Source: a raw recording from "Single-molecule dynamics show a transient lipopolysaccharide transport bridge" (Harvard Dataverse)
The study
The authors image single dye-labelled subunits (LptA, B, C, D or E) of the machine that carries LPS from the inner to the outer membrane of bacteria, inferred to be live Escherichia coli. Some recordings are for tracking, others for spot lifetimes; some use induced proteins or LpxC inhibition, with controls.

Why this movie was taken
It is one of several lifetime recordings of LptC, the inner-membrane-anchored subunit, in untreated cells. Grey is labelled LptC (tag and exact dye unknown) in TIRF, which lights only the cell side next to the coverslip. Cell outlines are not shown and no stimulus is recorded. The 150 frames, 0.50 s apart, cover 0 to 74.8 s, the start of a 200 s recording. The 30.7 µm square is a spot-rich crop enlarged to 0.080 µm per pixel, lightly smoothed, with a static background subtracted and fixed contrast; the brightest objects saturate. Bleaching and drift are uncorrected. Spots are diffraction-limited, may vanish by bleaching, blinking or leaving the lit zone, and some may be dye on the glass. Brightness and spot counts cannot be compared between movies.

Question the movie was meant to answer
How long do individual LptC spots remain visible in untreated cells?

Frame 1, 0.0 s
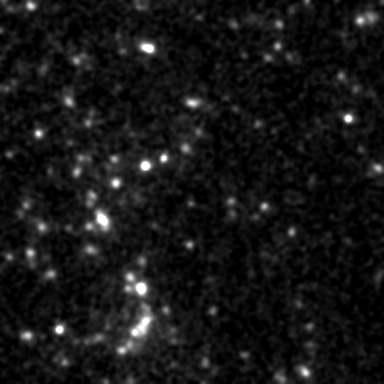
LptC works inside the Lpt machine, which moves newly made LPS from the inner membrane to the cell surface. In work on E. coli, the ATPase LptB pairs with LptF and LptG to pull LPS out of the inner membrane. LptC is anchored beside them by one transmembrane helix and passes LPS through its periplasmic domain to LptA. LptA can bridge the periplasm to LptD and LptE, which insert LPS into the outer membrane. An LptC docked in a bridge should be held nearly still, because the outer-membrane end barely diffuses, whereas a free LptC should wander in the inner membrane and blur. The recording therefore asks how long each spot lasts, with the caveat that dye bleaching can end a spot while the complex survives.

At the start, labelled LptC already shows as many separate, compact spots, consistent with single or few molecules held in place near the coverslip. Round isolated spots sit among elongated ones and a crowded, curved chain, where several molecules probably lie within one cell or in neighbouring cells. The brightest may hold several dyes, or be dye on the glass. The faint haze between some spots could be mobile or deeper LptC. One frame cannot separate bound from moving molecules.

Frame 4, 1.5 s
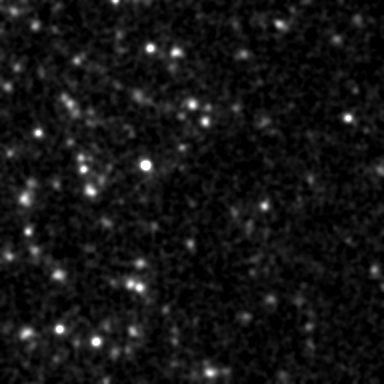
LptC now separates into two behaviours. Some molecules stay put for all 1.5 s as round, steady spots, including several of the brightest isolated ones. This is what LptC docked in a bridge would do, though dye on the glass would look the same. Others change within a single 0.5 s step. The crowded curved chain breaks up into haze and a few weaker spots by 0.5 s, and a bright elongated spot resolves into two, then smears into a curved streak and is largely gone by 1.5 s. These LptC molecules are probably diffusing in the inner membrane around the curved cell surface. Inner-membrane proteins in other studies can move a few tenths of a micrometre in this time, so losses here need not be bleaching.

Beside its dimmer neighbour, one very bright, stationary spot drops sharply between 1.0 and 1.5 s, suggesting that one of several dyes bleached or one molecule left. New spots also appear, probably by diffusing in or slowing down. Compactness in the first frame therefore did not by itself mean that LptC was held.

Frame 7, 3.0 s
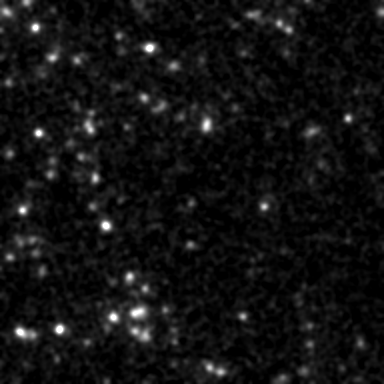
LptC molecules keep moving between held and mobile states, and this interval shows how differently a visible spell can begin and end. The brightest isolated spot stays put through 2.0 s, then is gone by 2.5 s, leaving no residue or nearby blur. Bleaching or blinking explains that better than slow diffusion, although fast release is possible. This abrupt loss makes several independently bleaching dyes less likely there, but saturation could hide earlier steps. A held spot on the sparse side instead dims in place and persists, probably through loss of one of several dyes or a fluctuation.

In the crowded region, one LptC spot becomes compact and bright by 2.0 s where only a faint patch had been, then stays fixed to 3.0 s, as if captured by a bridge. The dim chain of molecules beside it disperses. Below, a tight pair blurs and spreads apart, and a new cluster appears nearby in one step, too fast to trace individual molecules. Other isolated spots remain fixed throughout, through docking or glass attachment.

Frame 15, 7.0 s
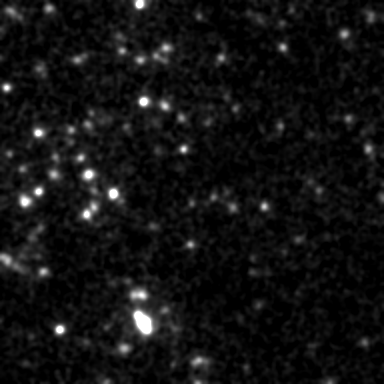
LptC keeps exchanging between held and mobile states, and how long it stays in view differs widely between molecules. A few isolated spots, including the bright one beside the crowded region, keep their place for all 4 s, as expected of LptC docked in a bridge, though dye on glass would also fit. Another compact spot stays within about 0.2 µm to 4.0 s, then lies about 0.7 µm away at 4.5 s, dims, and is gone by 5.5 s, which suggests release and diffusion in the inner membrane more than simple bleaching.

In the crowded region the bright pair breaks up by 5.0 s. By 6.5 s LptC gathers there into a saturating cluster, still intense and elongated at 7.0 s. Several molecules probably converged within one or two cells, or a labelled aggregate or cell part entered the lit zone; one captured LptC would not explain it.

The area above the crowded region, where that compact spot was lost, holds few spots at 5.5 s and refills with compact ones by 7.0 s, so LptC signal returns through arrival or recovery from blinking. A reoccupied site could therefore be mistaken for one long binding event.

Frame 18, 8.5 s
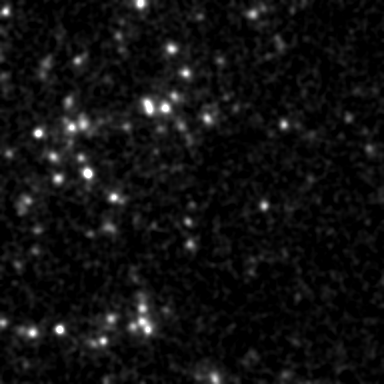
LptC did not form a stable aggregate here. The saturating cluster in the crowded region is still intense at 7.5 s, splits by 8.0 s into separate spots with a trail leading away, and at 8.5 s is a small group of weaker ones. Several molecules that converged within a cell and then dispersed along its inner membrane would explain this, with some bleaching or leaving the lit zone, and it weakens the aggregate idea raised at 7.0 s.

Nearby, bright LptC spots show how dwell times can be misread. One stretches at 7.5 s, is gone at 8.0 s, and a dimmer spot lies about 0.3 µm away at 8.5 s, so a second molecule, or the same one returning, probably took its place. Another fades to a smear at 7.5 s, then is bright again by 8.0 s, consistent with blinking or replacement.

The bright isolated spot beside the cluster never moves, so LptC there is docked, or its dye is on glass.

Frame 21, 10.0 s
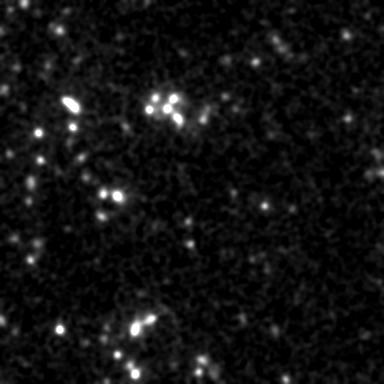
LptC keeps redistributing within small patches, probably single cells or close neighbours, while a minority of molecules stays anchored. In one crowded patch, five separate spots at 9.0 s give way to a bright doublet by 9.5 s and an elongated, saturating pair at 10.0 s. In the neighbouring patch, two bright spots become five compact ones within about 2 µm, roughly a cell length. One of these barely moves from 9.0 s on, as a docked molecule would, while the others appear or shift around it. Arrival by diffusion, recovery from blinking or entry into the lit zone could each supply the new spots, and 0.5 s steps cannot link identities.

Below, a compact LptC spot smears into a streak at 9.0 s, then compact spots return nearby, favouring movement over bleaching. Two bright isolated LptC spots near the crowded regions and two dimmer ones farther away keep their places, whereas another isolated one dims at 9.0 s and is gone by 9.5 s, more like bleaching or blinking than a visible slide away.

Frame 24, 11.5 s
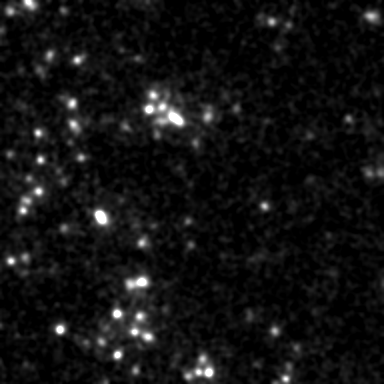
Anchored LptC sites now last while the molecules around them turn over. In the patch between the two crowded regions, one LptC spot keeps its place but brightens from modest at 10.0 s to saturating at 11.0 s, as its neighbours blur and then vanish. By 11.5 s it is elongated, so at least two emitters probably overlap there. Neighbours joining it would fit, as would dyes recovering from blinking, and such a site would overstate the lifetime of one molecule.

At the other extreme, a nearby LptC is compact and bright only at 11.0 s, dim at the same place before and after. That suggests very brief docking, or blinking.

The lower bright doublet loosens into dispersed spots, and a new bright pair replaces a faint spot 2 to 3 µm away, too far to link confidently. In the five-spot patch, the previously steady LptC holds through the reshuffling, which supports docking, though dye on glass remains possible.

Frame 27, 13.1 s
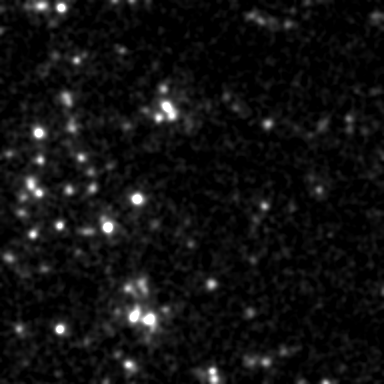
LptC is being captured, or at least slowed, at some sites while others change occupants. Between the crowded patches, one molecule goes from a diffuse smear at 12.6 s to a compact, saturating spot about 0.4 µm away at 13.1 s, as expected if a wandering LptC docks, though unrelated arrival or blinking recovery could look similar. To its left, the site that flashed at 11.0 s is bright again by 12.0 s and stays bright for a second within about 0.4 µm, so that flash was not simply one very brief docking; blinking or repeated visits fit better.

The site that brightened at 11.0 s now looks less like one anchored LptC: its signal weakens at one end and strengthens at the other, ending about 1 µm away. Two emitters trading brightness, or one sliding, would explain this.

Near the left edge, LptC fills a small group of spots by 12.6 s that has largely dispersed by 13.1 s. Several isolated spots hold their places throughout, one brightening as it does, so a fixed position does not guarantee a constant emitter number.

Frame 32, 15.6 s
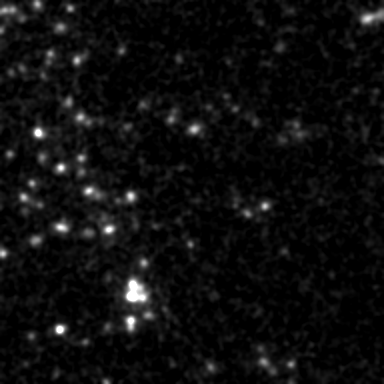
LptC lets go of some sites soon after settling. The saturating spot between the crowded patches, which I proposed as newly captured at 13.1 s, lasts to 13.6 s and is almost gone by 14.1 s. A dimmer one then settles about 0.4 µm away, so any docking was brief, although bleaching and a new arrival also fit. Its bright neighbour holds until 14.1 s, dims, is lost at 15.1 s and returns almost in place by 15.6 s, through blinking or replacement.

In the lower crowded patch, LptC signal shifts about 2 µm, roughly a cell length. The bright lower pair fades by 14.6 s as an upper pair sharpens, then becomes a saturating group. Molecules probably redistributed within a cell, or neighbouring cells changed independently. The upper crowded patch instead disperses to weak spots.

One LptC on the sparse side holds its place while a curved chain of molecules comes and goes beside it. Two brighter isolated ones also stay fixed, through docking or glass attachment.

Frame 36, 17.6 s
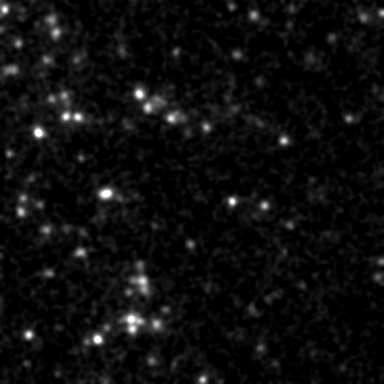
LptC ends its visible spells here in two distinct ways. One of the bright isolated LptC spots near the lower crowded patch holds its place to 17.1 s and is gone by 17.6 s without dimming first. Bleaching or blinking fits best, so its complex may survive, though fast release is possible. The other, near the left edge, still does not move.

In the crowded patch, the saturating LptC group collapses into a weak streak by 16.1 s, so it was another transient gathering of mobile molecules. Two compact spots form there by 16.6 s, hold at 17.1 s and then fade, while the doublet below persists as neighbours come and go.

On the sparse side, one LptC appears at 16.6 s and stays fixed for a second beside a longer-lived neighbour, consistent with fresh docking or recovery from blinking. Farther up, LptC brightens into a line of spots about 6 µm long that keeps reshuffling, probably mobile molecules within one long cell or cells end to end.

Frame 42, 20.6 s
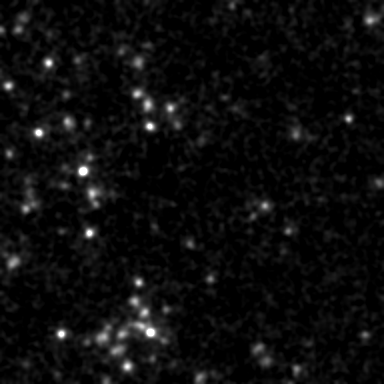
LptC is being held in some places and released in others. Between the crowded patches, the saturating spot dims by 18.1 s, and by 18.6 s LptC forms a line of four spots nearly 5 µm long, probably mobile molecules in one long cell or cells end to end. The lowest stays in place for about 2.5 s, dims from 19.1 s and is gone by 20.6 s.

Above it, a faint LptC smear at 18.1 s becomes saturating by 19.1 s, creeps about 0.4 µm, then stops for the last half second. Slowing before docking would fit, although changing emitters could also shift the spot.

On the sparse side, one fixed LptC dims at 19.1 s as haze spreads beside it and is lost by 19.6 s, favouring release over bleaching alone. Another returns in place after fading at 18.1 s, more like blinking or replacement. In the lower patch, LptC gathers to saturation at 19.6 s and splits by 20.1 s, again a transient crowd. The bright isolated LptC in the upper left holds its place throughout.

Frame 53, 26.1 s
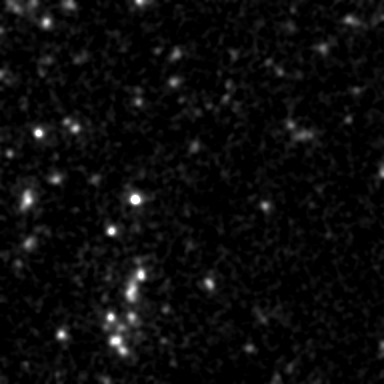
LptC spans a wide range of visible lifetimes here, with a few sites outlasting repeated turnover around them. One in the upper crowded patch appears by 22.6 s, stays fixed to 25.1 s and is dim by 26.1 s, a spell of about 3 s consistent with docking, though bleaching or blinking could end it. The saturating spot I suggested was docking at 20.6 s is gone by 21.6 s, which weakens the idea of stable capture.

Nearby in the upper patch, LptC forms a line about 4 to 5 µm long at 24.1 s, becomes a saturating cluster at 25.1 s and has dispersed by 26.1 s. The lower patch thins until 24.1 s, then refills by 25.1 s. Permanent bleaching alone cannot explain that return; diffusion, blinking recovery or entry into the lit zone could.

Bright isolated spots at the left and beside the lower patch, and a dimmer one on the sparse side, keep their places throughout, so docking or dye on glass remains unresolved.

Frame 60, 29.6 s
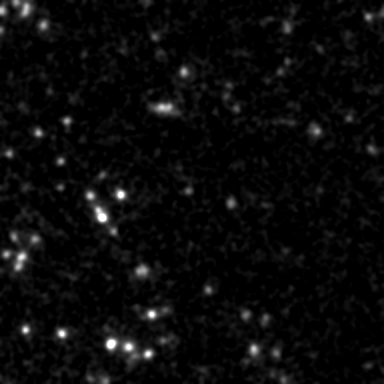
LptC is again being held and released, and one long-lived site now shows why spot lifetime is not molecule lifetime. The bright isolated LptC at the upper left keeps its place but dims between 27.1 and 28.1 s and stays dimmer, so several dyes probably shared that spot and some bleached, or some molecules left.

In the lower patch, LptC gathers to saturation by 27.1 s and thins by 28.1 s. One compact spot at its edge strengthens by 27.1 s and barely moves to 29.6 s, as docking would predict while mobile molecules disperse. Beside the fixed isolated LptC to its left, a second appears at 27.1 s, lies about 0.4 µm off its first place at 28.6 s, comes partly back at 29.1 s and is lost by 29.6 s. Small back-and-forth movement fits confined or weakly tethered LptC better than steady drift away. A third brightens about 1.5 µm farther off over the same second, so exchange of molecules could also contribute.

Between the patches, one saturating LptC vanishes within 0.5 s, probably by bleaching or blinking. In the upper middle, another bright spot smears into a streak from 29.1 s, favouring release, although several emitters could overlap.

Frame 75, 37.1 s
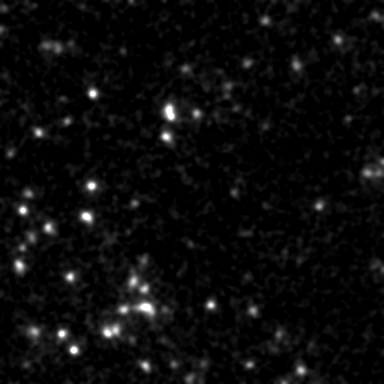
LptC appears to be captured at several sites that outlast the turnover around them. Beside the fixed isolated LptC next to the lower patch, a second one appears between 31.1 and 32.1 s and keeps its place to 37.1 s, a spell of at least 5 s so far. On the sparse side, a dimmer LptC does the same from 31.1 s. Docking in a bridge would explain both, though a dye landing on glass or recovering from blinking could look alike.

In the upper middle, the smear I read as release at 29.6 s is followed in nearly the same place by a pair about 0.8 µm apart, fixed from 31.1 to 33.6 s. The pair then merges and shifts by up to about 0.5 µm, and by 36.6 s two saturating spots stand closer together there. LptC was therefore held for a few seconds and then rearranged or replaced, so the site does not record one continuous retention.

Elsewhere LptC stays mobile. The saturating signal between the patches is lost by 34.6 s, then bright LptC returns nearby by 36.1 s. The lower patch thins at 33.1 s and refills by 37.1 s, so disappearance is again not permanent bleaching alone.

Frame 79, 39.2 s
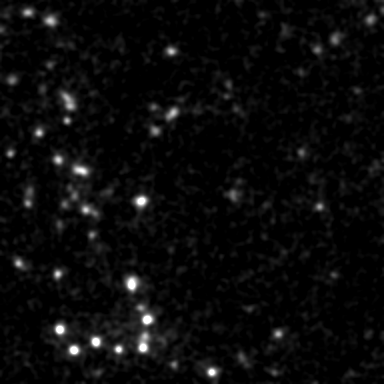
LptC is leaving sites that had looked well anchored, while new compact spots form around them. In the upper middle, the saturating pair that stood there from 36.6 s is gone by 37.7 s and its lower neighbour by 38.2 s. Abrupt losses suggest bleaching, blinking or fast release, and an elongated spot near the same place at 39.2 s again shows how reoccupation could inflate a dwell time. At the upper left, a bright LptC stays fixed to 38.2 s and has vanished by 38.7 s without sliding.

In the lower patch, LptC signal streaks at 38.2 s, then resolves into compact spots; one barely moves from 37.7 s, as docking would predict, while two others shift about 0.3 µm. Beside it, one of the two steady spots is lost as a brighter one appears about 0.4 µm away at 39.2 s, exactly where the isolated LptC that was lost at 17.6 s had been. One occupant moving between two anchor points, or recapture or blinking recovery at the old site, would explain this; the other steady spot holds. Between the patches, a newly bright LptC creeps rather than stops, fitting slow or confined diffusion better than rigid docking.

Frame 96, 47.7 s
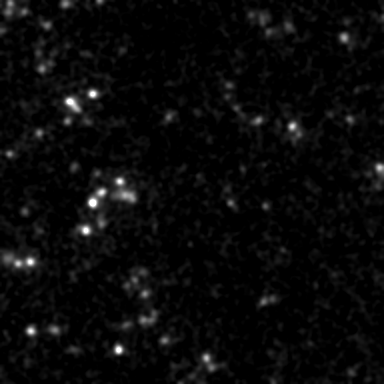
LptC is held again in the upper left: two bright spots about 2 µm apart, where signal had been faint or absent at 40.7 s, are in place by 42.2 s and hold to 47.7 s. Spells of at least 5 s fit docking, possibly in one cell. One of the two sits within about 0.05 µm of the site whose LptC vanished at 38.7 s, so the site was either reoccupied, as a lasting bridge could allow, or its dye recovered from blinking. Two dimmer sites nearby never move.

In the lower patch, the compact LptC I noted from 37.7 s still holds, while its neighbours end at different times: two are lost between 40.7 and 42.2 s, and another holds to 44.7 s, dims by 46.2 s and leaves only a faint trace. Bleaching or release could do this. Nearby, one site saturates at 42.2 s, has dispersed by 43.2 s and is bright again almost in place at 44.2 s and at 46.2 s, through blinking, recapture or replacement.

Between the patches, bright LptC keeps its place until 43.2 s, shifts and elongates at 44.7 s, then is gone, favouring release. Mobile molecules probably refill that area by 47.7 s.

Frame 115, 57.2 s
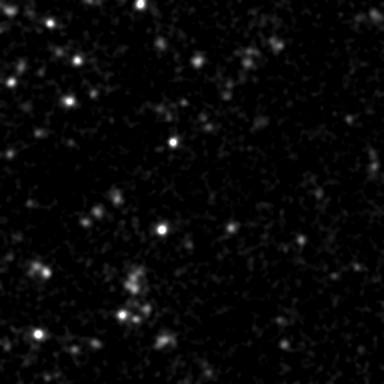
LptC is held for longest among the upper-left sites. Of the two bright spots seen since 42.2 s, one stays fixed to 57.2 s, so its spell is at least 15 s, while its partner dims in place by 52.2 s and remains faint, more like losing one of several emitters, by bleaching or release, than wandering. A third LptC about 3 µm away appears by 49.2 s and does not move for 8 s, consistent with docking, though a dye landing on glass would look the same. It sits within about 0.05 µm of a site that held a dimmer LptC from the start until about 28 s and was then dark for 20 s, so the same place can hold LptC twice.

In the lower patch, the compact LptC held since 37.7 s saturates and elongates from 48.2 s, looks double at 54.2 s and is gone by 57.2 s. That site stayed lit for about 19 s, but with more than one emitter, so it is not one molecule's lifetime. At the lower left, a bright LptC creeps about 0.5 µm, fades by 52.2 s, and another shines nearby at 57.2 s.

Between the patches, LptC spreads into a line about 6 µm long at 52.2 s, gathers into two saturating spots, then disperses by 55.7 s, as mobile molecules would. To the right of them, one LptC switches on within a single frame at 55.2 s and stays bright and fixed.

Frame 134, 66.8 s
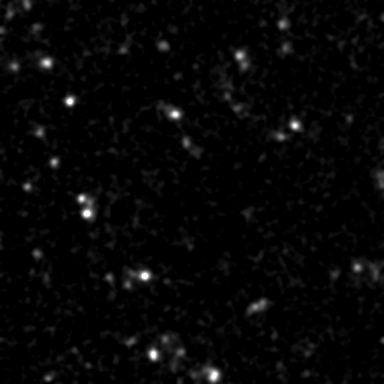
LptC stays held at one upper-left site while most of its neighbours end their spells. The bright molecule present since 42.2 s has not moved by 66.8 s, a spell of at least 24 s. If it is one dye, bleaching does not always end a spot early here, though several dyes or dye on glass could also last. The third site, about 3 µm away, is gone by 58.7 s after 8 to 10 s. Of two dim fixed sites nearby, one persists. The other, nearer the left edge, had been lit at nearly constant brightness since 0.0 s and is lost in one step by 63.8 s, a completed spell of about 63 s. Steady signal and a single drop suggest one emitter that finally bleached, which would suit a long-lived bridge or dye on glass equally well.

To the right of the area between the patches, the isolated LptC that switched on at 55.2 s holds to 60.7 s and is gone by 62.2 s without moving, through bleaching or fast release. Between the patches, a bright LptC stays fixed from 58.7 to 60.2 s; another appears 0.8 µm away at 63.8 s and holds to 66.8 s while neighbours join and leave, as brief docking among mobile molecules would predict.

The lower patch almost empties at 60.2 s and refills by 62.2 s, so most of its LptC is probably mobile.

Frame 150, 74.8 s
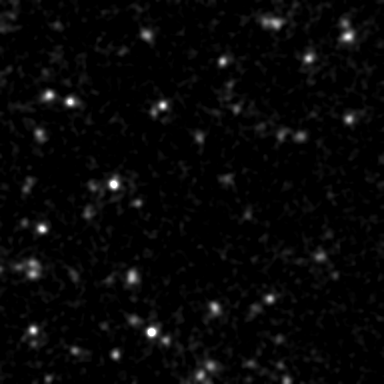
LptC again shows the full range of retention, from sites renewed within seconds to one that outlasts this part of the recording. The upper-left molecule seen since 42.2 s is still bright and unmoved at 74.8 s, a spell of more than 32 s. A dimmer site nearby also persists. On the sparse side, LptC becomes bright where signal had been faint and stays fixed from 70.8 s, consistent with docking. Dye on glass remains possible for all three.

Between the patches, the bright LptC noted at 66.8 s dims by 68.3 s, but weak signal flickers in place to the end while neighbours reshuffle, suggesting several emitters or repeated occupancy.

At the lower left, one LptC at 68.3 s elongates at 69.3 s and is two spots about 0.7 µm apart at 69.8 s. Both dim, and by 72.3 s only the second position is bright. It keeps its place to 73.8 s, then shifts back about 0.4 µm by 74.8 s. A handover or short movement would look alike, so linking them would overstate a dwell. Visible lifetimes here therefore mix binding, bleaching, blinking and replacement.

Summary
LptC sits beside LptB2FG in the inner membrane and hands LPS to LptA. In other work, LptA forms bridges to LptD/E in the outer membrane. An LptC docked in a bridge should be nearly still, while a free one should wander and blur; in E. coli, another inner-membrane protein, TolA, does become nearly immobile when coupled to outer-membrane proteins [PMC5852019].

The movie shows both behaviours throughout. Within 1.5 s, some LptC spots hold their place while a crowded chain disperses. In small patches, probably single cells or neighbours, LptC repeatedly gathers and scatters: a saturating cluster at 7.0 s has broken into weaker spots by 8.5 s, and the lower patch nearly empties at 60.2 s and refills by 62.2 s. Meanwhile a few sites outlast this turnover, for tens of seconds. Molecules probably switch between mobile and held states, but glass-bound dye could mimic holding. Across this exchange, the number of bright spots per frame falls from about 36 to 16. A similar loss in other LptC recordings makes bleaching the likely cause; with no stimulus recorded, nothing suggests a change in the cells.

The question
Partly answered. Most bright spots are brief: of about 2,200 linked appearances, 74% last a single 0.5 s frame, 7% reach 2 s and 1.4% (30) reach 5 s, with some links made by chance in crowded patches. At the other end, one upper-left site is lit for more than 32 s (42.2 to 74.8 s), a dim left-edge site for 63 s before vanishing in one step, and another upper-left site for all 74.8 s while its brightness falls. The longest are cut off by the recording. These are not binding times. In a companion LptC recording with dark gaps, spot number falls by 44% over the same 150 exposures although they span 191 s, and its longer spells resemble those here in frames more than in seconds. Light-driven bleaching therefore probably ends many long spells, although the recordings differ in day and cells.

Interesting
1. LptC signal returns to old positions. The isolated site left of the lower patch is lit to 17.1 s, empty while a spot 0.4 µm away is lit (18.6 to 38.7 s), and lit again from 39.2 s within about 0.05 µm. An upper-left site is lit to about 28 s, dark for 20 s, then lit more brightly from 49.2 to 57.7 s, equally close. Chance coincidence is unlikely. Long-lived bridges recapturing LptC, blinking, or a sticky spot on the glass could explain this. Return is fairly sure, cause unknown. Test with two-colour LptC and LptD, and fixed-cell dye controls.

2. Some LptC creeps: one compact spot between the patches shifts about 0.6 µm over 1.5 s (18.6 to 20.1 s), then stops for 0.5 s. This might be a partly assembled or weakly tethered complex. Low confidence, since overlapping emitters could mimic it. Test with faster tracking at sparse labelling, and with LptA depletion.

3. LptC gathers briefly within patches (7.0 to 8.5 s; 24.1 to 26.1 s). Chance crowding in one cell is likeliest; transient assembly hubs are possible. Low confidence. Test with cell outlines, simulated diffusion and an unrelated inner-membrane protein.

